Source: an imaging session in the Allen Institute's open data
# A 4 Hz pulse and a split between cell bodies and surface branches in layer 6 neurons of visual cortex

Layer 6 corticothalamic neurons carry the visual cortex's reply to the thalamus. In this mouse the reply came in two forms. While the animal walked, and for about half a minute afterwards, the cells answered a moving pattern with steady activity. Once it had settled, the same answer was often chopped into pulses, about four a second, shared across the whole imaged patch. The cells reported the direction of motion accurately in either form.

The session also caught the two ends of this cell population at once: cell bodies deep in the cortex, and fine branches just under its surface. The two ends disagreed. On average, fast motion was the best stimulus for the cell bodies, yet the surface branches preferred slow motion, and fast motion pushed some of them below their resting level.

## The cells and the experiment

Other work has shown that these neurons excite the visual thalamus directly and inhibit it through the thalamic reticular nucleus. They also recruit inhibitory cells that turn down the cortical layers above them (Olsen et al., 2012; Bortone et al., 2014). Recorded with electrodes in anaesthetised mice, they fire very sparsely and are sharply tuned, and they receive substantial input from higher visual and retrosplenial cortex (Vélez-Fort et al., 2014). They are therefore well placed to regulate how much visual information the cortex receives.

Here the Ntsr1-Cre line put the fast calcium indicator jGCaMP8s into these neurons in a male mouse nearly seven months old. Six planes in primary visual cortex, each 400 µm across, were imaged about 14 times a second for an hour. Three planes, at 402 to 464 µm, yielded 407 cell bodies. Three more, at 26 to 77 µm, yielded 131 small pieces of branch and patches of finer fibres, all called branches below. They are presumably dendrites in or just under layer 1, though some could be axons. The deep planes are shallow for layer 6, so the cells' identity rests on the genetic label.

The mouse had no task. It watched 1,096 drifting gratings, each lasting two seconds, in eight directions. In alternating blocks, either contrast varied from 5% to 80% at a drift rate of 1 Hz, or drift rate varied from 1 to 15 Hz at 80% contrast. Below, "slow" means 1–2 Hz and "fast" means 8–15 Hz, both at high contrast. The mouse moved for only 8% of the hour, mostly in 15 bouts. This "running" was really a walk of about 5 cm/s. The logged stimulus times were one second late, and all timings here are corrected for that.

## Quiet cells with a very readable message

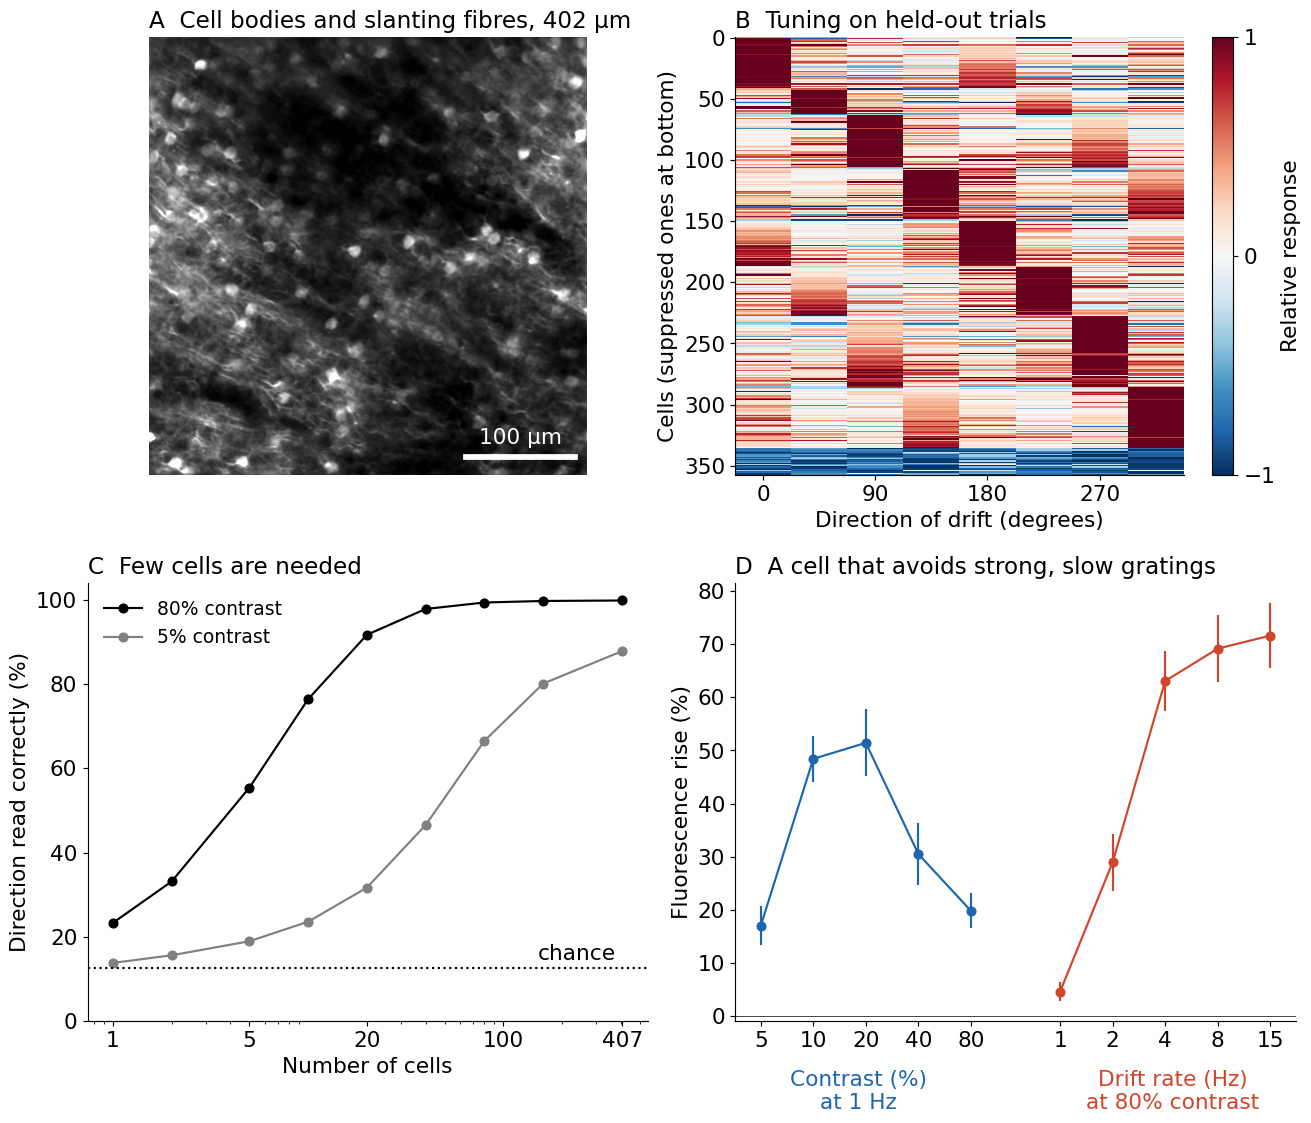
Gratings excited 336 of the 407 cells (83%). These cells were nearly silent on a blank screen, and their best grating raised their fluorescence by a median of 47%. Their tuning was sharp (panel B). The orientation at right angles to the preferred one typically gave less than a tenth of the best response, and about a third of the cells favoured one direction at least threefold over its opposite. They were also sensitive: 48% responded detectably at 5% contrast. Another 22 cells (5%) did the reverse, staying active on the blank screen and quietening during gratings, though only 13 of them dimmed before the glow of the surrounding fibres was discounted.

A small handful of cells was enough to tell which of the eight directions was on the screen (panel C). On held-out high-contrast trials, ten randomly chosen cells gave the right answer 76% of the time, 20 cells 92% and 40 cells 98%, against a chance level of 12.5%. The whole population made one error in 661 trials, and was still 88% correct at 5% contrast. Its activity between 70 and 140 ms after a strong grating appeared already gave 71%.

The sharp tuning agrees with the electrode work, but the large responsive fraction is less expected of a famously sparse cell type. Part of the explanation is probably that this mouse was awake and each cell was offered 72 different gratings, and part that imaging overlooks cells that never fire.

## In the resting mouse, responses break into pulses

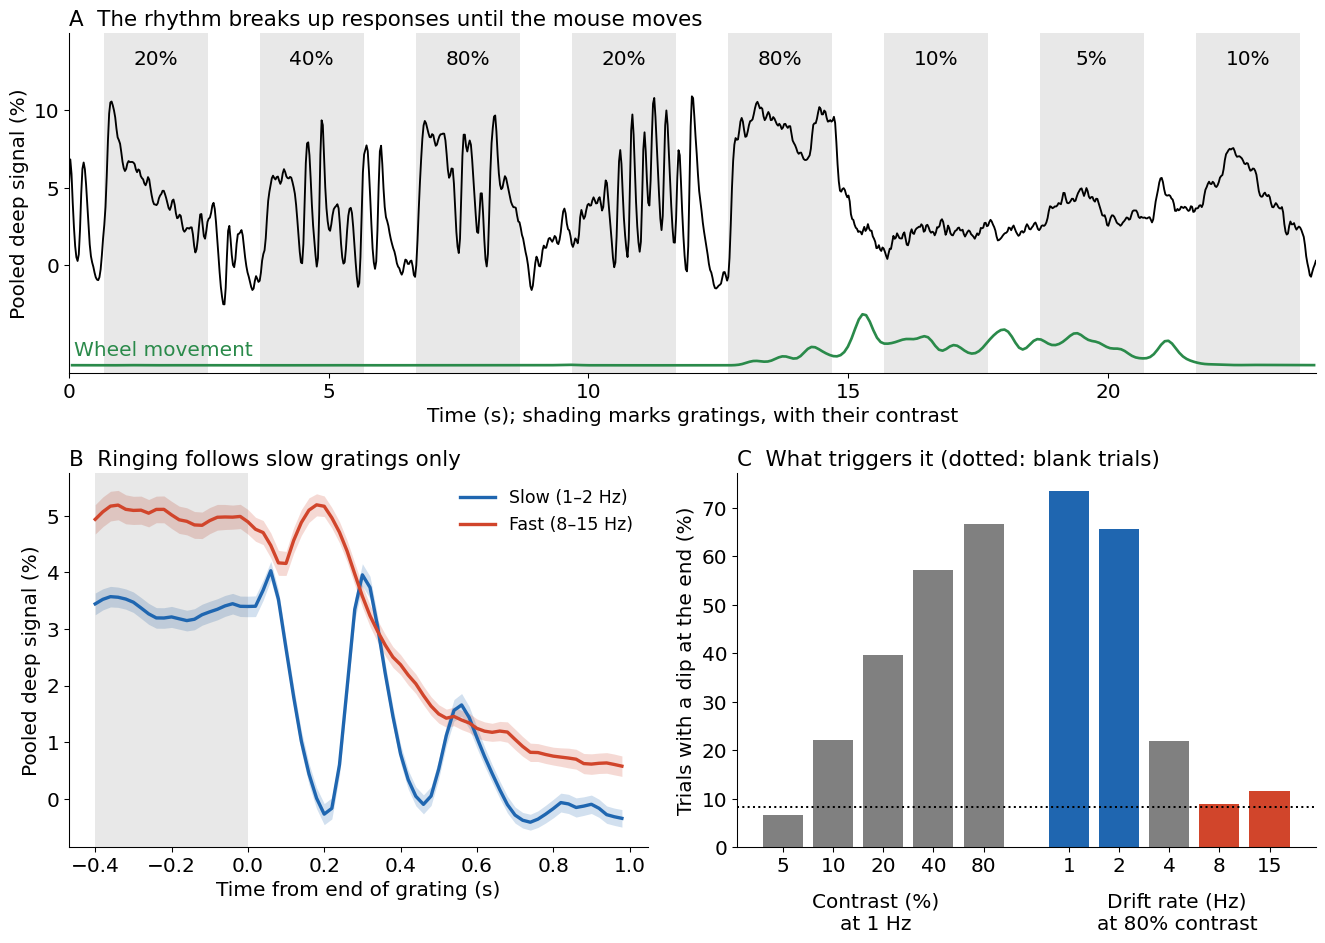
The pooled glow of the labelled fibres between the deep cell bodies gives a fast readout of the whole population. During many gratings it rose, collapsed almost to baseline, recovered and collapsed again (panel A). Successive dips came a median of 0.26 s apart, or about 4 Hz. A sustained train typically had four dips, and the longest had nine.

Two or more dips interrupted 35% of the 1,007 gratings shown while the mouse was still, and none of the 89 shown while it ran. A looser or stricter definition of a dip moved the first figure between 46% and 25% and left the second at zero. Visual drive seemed to bring the rhythm out. Dips were about 3.5 times as frequent during the grating series as during six minutes of blank screen, although they are also easier to see when activity is high.

The circuit set the pace itself. While drift rate changed fifteenfold, the interval between dips stayed between 0.21 and 0.26 s. Opposite sides of the field, about 300 µm apart, pulsed together with a correlation of 0.91.

The cell bodies took part. Of the 407, 95% dipped with the population, and 45% still did so after all the surrounding glow was discounted. None moved the opposite way. A cell dipped nearly three times as deeply when it was responding to a grating it preferred as when it was idle. That fits an interruption of firing better than a movement of the brain, as does the rhythm's absence during running.

The pulses cost the cells some strength but little meaning. Tuned responses were 21% smaller on rhythmic trials than on still trials without dips, and about half of that gap remained between trials close together in time. Twenty cells gave the direction correctly on 88% of rhythmic trials and 94% of smooth ones.

This is very probably the 3–5 Hz rhythm known from electrical recordings in mouse visual cortex, which reduces cortical responsiveness (Einstein et al., 2017) and has been tied to the loop between thalamus and cortex (Nestvogel and McCormick, 2022). This session shows that the cortical cells forming the return arm of that loop are broadly caught up in it. The likely mechanism is alternating inhibition and rebound firing in the thalamus. Whether layer 6 helps to drive each cycle or only follows cannot be told here.

## The end of a slow grating makes the circuit ring

The most dependable trigger was the disappearance of a stimulus, which is known to set off a similar rhythm in other cell types of this area (Haziza et al., 2025). When a slow grating ended, the population dipped at 0.20 s, rebounded at about 0.3 s and dipped again at 0.46 s. The timing was so regular that the ringing survives averaging over hundreds of trials (panel B above).

In the still mouse, the first dip followed 68% of slow gratings but only 10% of fast ones, close to the 8% seen on blank trials. Its probability grew steadily with contrast, from 7% to 67% (panel C). It was just as likely when the preceding response had been smooth, so the ending could start the rhythm afresh. During running it followed only 4 of 20 slow gratings.

The surprise is that fast gratings drove the layer 6 cells harder, yet their ending did not set off the ringing. Nor do fast gratings simply forbid the rhythm, which appeared during 48% of the 15 Hz gratings in the still mouse. So the size of the response is not what decides, but the abruptness of its end might be. After a fast grating the population gave a last brief surge at 0.2 s, just when the dip would have come, and then faded gradually. One guess is that slow patterns engage a particular set of thalamic or upper-layer cells, and that the sudden loss of their excitation lets inhibition tip the loop into oscillation.

## Cell bodies favour fast motion, and surface branches favour slow

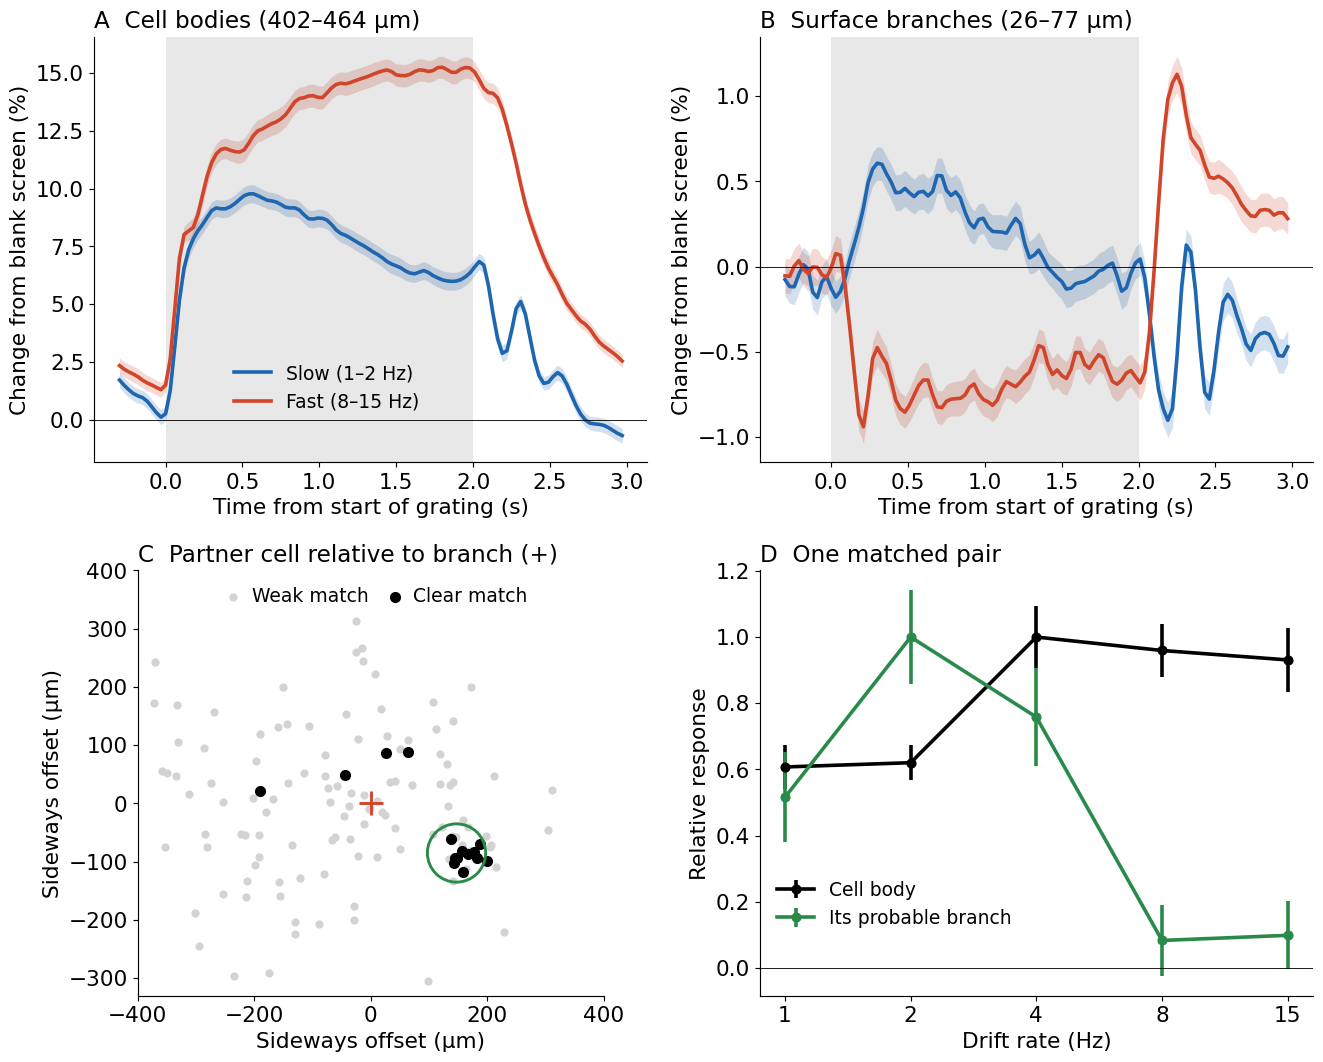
Averaged over all cell bodies and directions, slow gratings raised fluorescence by 8% and fast gratings by 14% (panel A). Among the excited cells, 49% responded best at 8 or 15 Hz and 28% at 1 or 2 Hz.

The surface branches leaned the other way. Of the 43 that gratings excited, 32 (74%) responded best at 1 or 2 Hz and only four at 8 or 15 Hz. Across all 131 branches, 57 were significantly less active during fast gratings than slow ones, and five were more active. Among cell bodies the corresponding counts were 91 and 172.

Fast gratings took the average branch 0.7% below its blank-screen level within about 0.2 s and held it there. This lasting suppression came from the plane at 77 µm, which held most of the branches; in the two shallower planes the average stayed near its resting level. When the grating ended, the branches overshot to about 1% above that level, while the cell bodies were winding down (panel B).

These signals are small, but they were consistent. The difference between slow and fast appeared in the raw fluorescence of all three surface planes, in both halves of the session, and on trials without the rhythm. Weak signals alone are unlikely to explain it, because about 40% of even the least reliable cell bodies favoured fast motion, against about 10% of the excited branches. Stray light from the deep planes would have made the branches brighter during fast gratings, and they grew dimmer.

Two explanations suggest themselves. The neurons that reach layer 1 could be a subtype that prefers slow motion. Alternatively, one neuron could respond differently at its two ends.

## Some branches can be matched to their probable parent cells

A few branches and cell bodies shared moment-to-moment fluctuations that neither the stimulus nor the general activity of the population explained. Sixteen branches had such a partner. For 11 of them the partner lay in almost the same relative position, about 355 µm deeper and 175 µm to one side (panel C). Random pairings never gave so large a cluster in 5,000 tries.

That displacement corresponds to a tilt of about 27 degrees, and it points along the slanting fibres visible among the cell bodies in the first figure. The simplest reading is that the cortical columns ran obliquely to the microscope, and that these 11 branches belong to ten of the imaged neurons. If so, at least some of these deep cells reach layer 1 or its border and are active there in step with the cell body.

Gratings excited the cell body in seven of the pairs. In five of those, the branch was less active during fast gratings than during slow ones for the same level of activity in the cell body, though only three branches clearly followed their cell body less closely. The other two pairs showed no clear difference. In one of the three (panel D), the cell body's response grew from 28% to 43% between slow and fast gratings, while the branch's fell from 5% to under 1%. In another, the cell body gave 33% at both speeds, while the branch went from 14% above its resting level to about 3% below it.

This favours a split within some single neurons, though it does not exclude a subtype as well. The pairs are few, and their correlations range from 0.51 down to 0.07, with both examples towards the weak end. A plausible mechanism is that fast motion recruits inhibitory cells that target distant dendrites and stop spikes from spreading up into them. Release from that inhibition would explain the overshoot. If this guess is right, image speed could decide when input arriving in layer 1 has access to the cells that regulate the thalamus.

## Running acts on two timescales

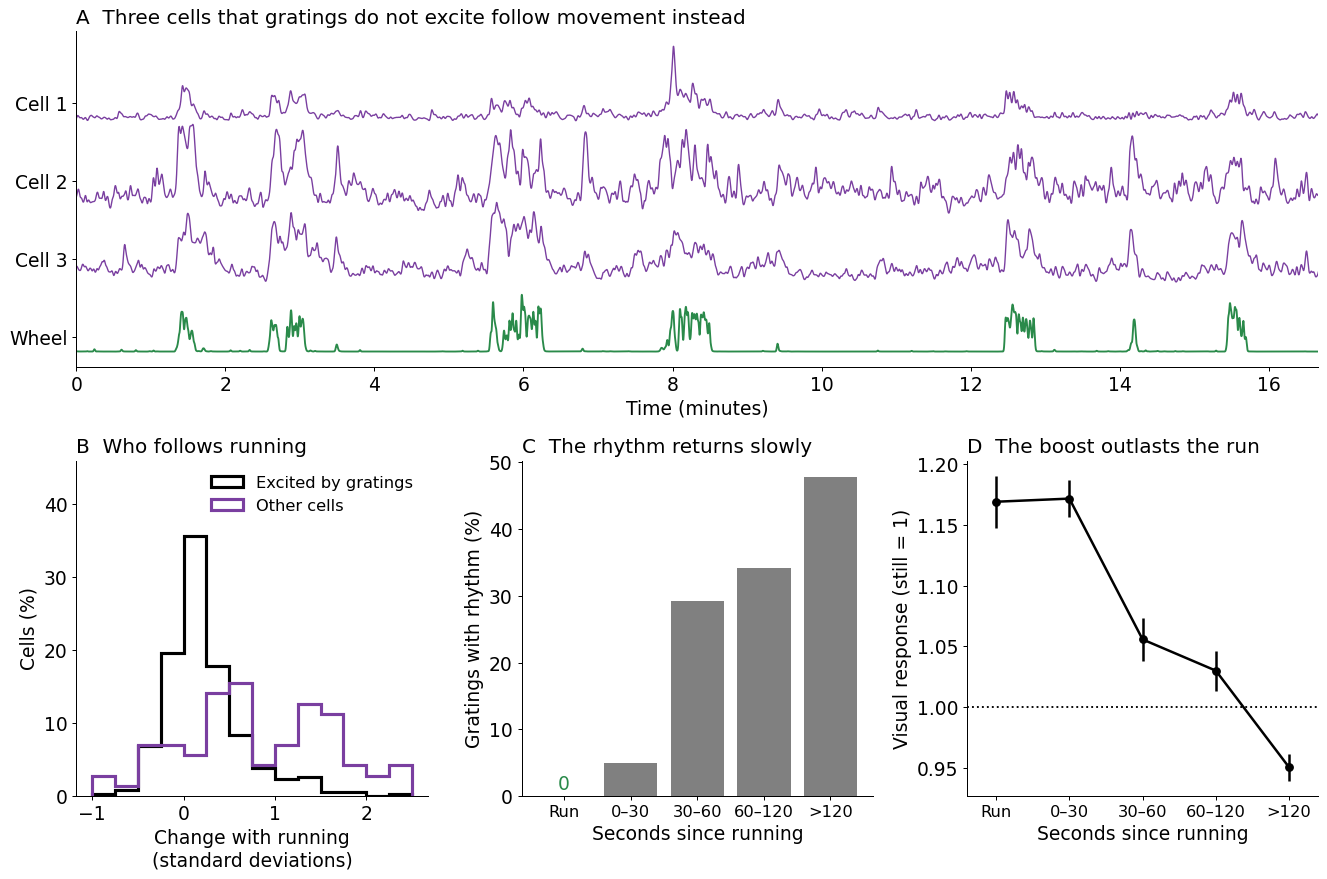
Running raised the activity of 211 cells and lowered that of 43, where chance would give about ten of each. Each cell behaved consistently: the pattern of changes correlated at 0.94 between alternate bouts. For the visually excited cells the effect was usually modest. The median response to preferred gratings grew by 20%, while 9% of cells more than doubled their response and 2% lost more than half.

The large effects were concentrated in the cells that gratings did not excite (panels A and B). Of these 71 cells, 42% rose by more than one standard deviation of their trial-to-trial activity, compared with 7% of the visually excited cells. The cells that followed running most strongly also lit up during the single bout on a blank screen, and rose about 85% as much during brief fidgets that barely turned the wheel. One had a matched surface branch that rose with it, which argues against a shift of focus. Twenty random cells could rank a running trial above a still one 94% of the time. The population therefore carries a signal of movement, or of the arousal that comes with it, alongside its visual one, and partly in different cells.

The movement-following cells lost about half their extra activity within a second or two of the mouse stopping, and nearly all of it within ten seconds. The state of the wider circuit lasted much longer (panels C and D). The population's tuned response was 17% above its still average during running, and about as high over the next 30 seconds. After more than two minutes of rest it was 5% below average. The rhythm returned over the same period, interrupting 5% of gratings in the first half minute, 29% in the second, and 48% after two minutes.

Responses also grew over the hour, by about a fifth, but that drift does not explain the after-effect. They were larger just after a bout than shortly before it in 12 of 14 bouts.

The brief signal could come from movement-related input from other cortical areas, or from a quick surge of arousal. The lingering one looks like a longer-lasting arousal, carried by a slow modulator such as acetylcholine or noradrenaline acting on cortex and thalamus. Neither the pupil nor these modulators were examined, so both assignments are inferences. What the session does show is that a motionless mouse can have its layer 6 in quite different states, depending on what it did a minute earlier.

## A few cells avoid strong, slow gratings

The oddest cells responded better to a faint grating than to a strong one. Eleven, about 3% of the population, showed this independently in both halves of the session. One (panel D of the first figure) brightened by 51% for a 1 Hz grating at 20% contrast. At 80% contrast it brightened by only 20% in one series of trials and 5% in the other. Yet at that same high contrast it brightened by about 70% when the grating drifted fast.

Cells picked for this trait in one half of the session kept it in the other. In their best directions they averaged 14–19% for faint slow gratings, 5–8% for strong slow ones and 18–25% for strong fast ones, although three of the eleven stayed quiet for strong gratings at either speed. The gap between faint and strong was much smaller before the surrounding glow was discounted, and only two cells then showed it in both halves. Its size is therefore uncertain, although the example cell showed it plainly either way.

For most of these cells, then, contrast as such is not what silences them. They may receive an excitation that is sensitive to faint and fast patterns, opposed by an inhibition that needs strong, slow ones. Strong, slow gratings are also the ones that best excite the surface branches and leave the circuit ringing. It is tempting to suppose that one slow-preferring pathway lies behind all three effects, but a single session in one mouse, without a recording from the thalamus, can only suggest it.

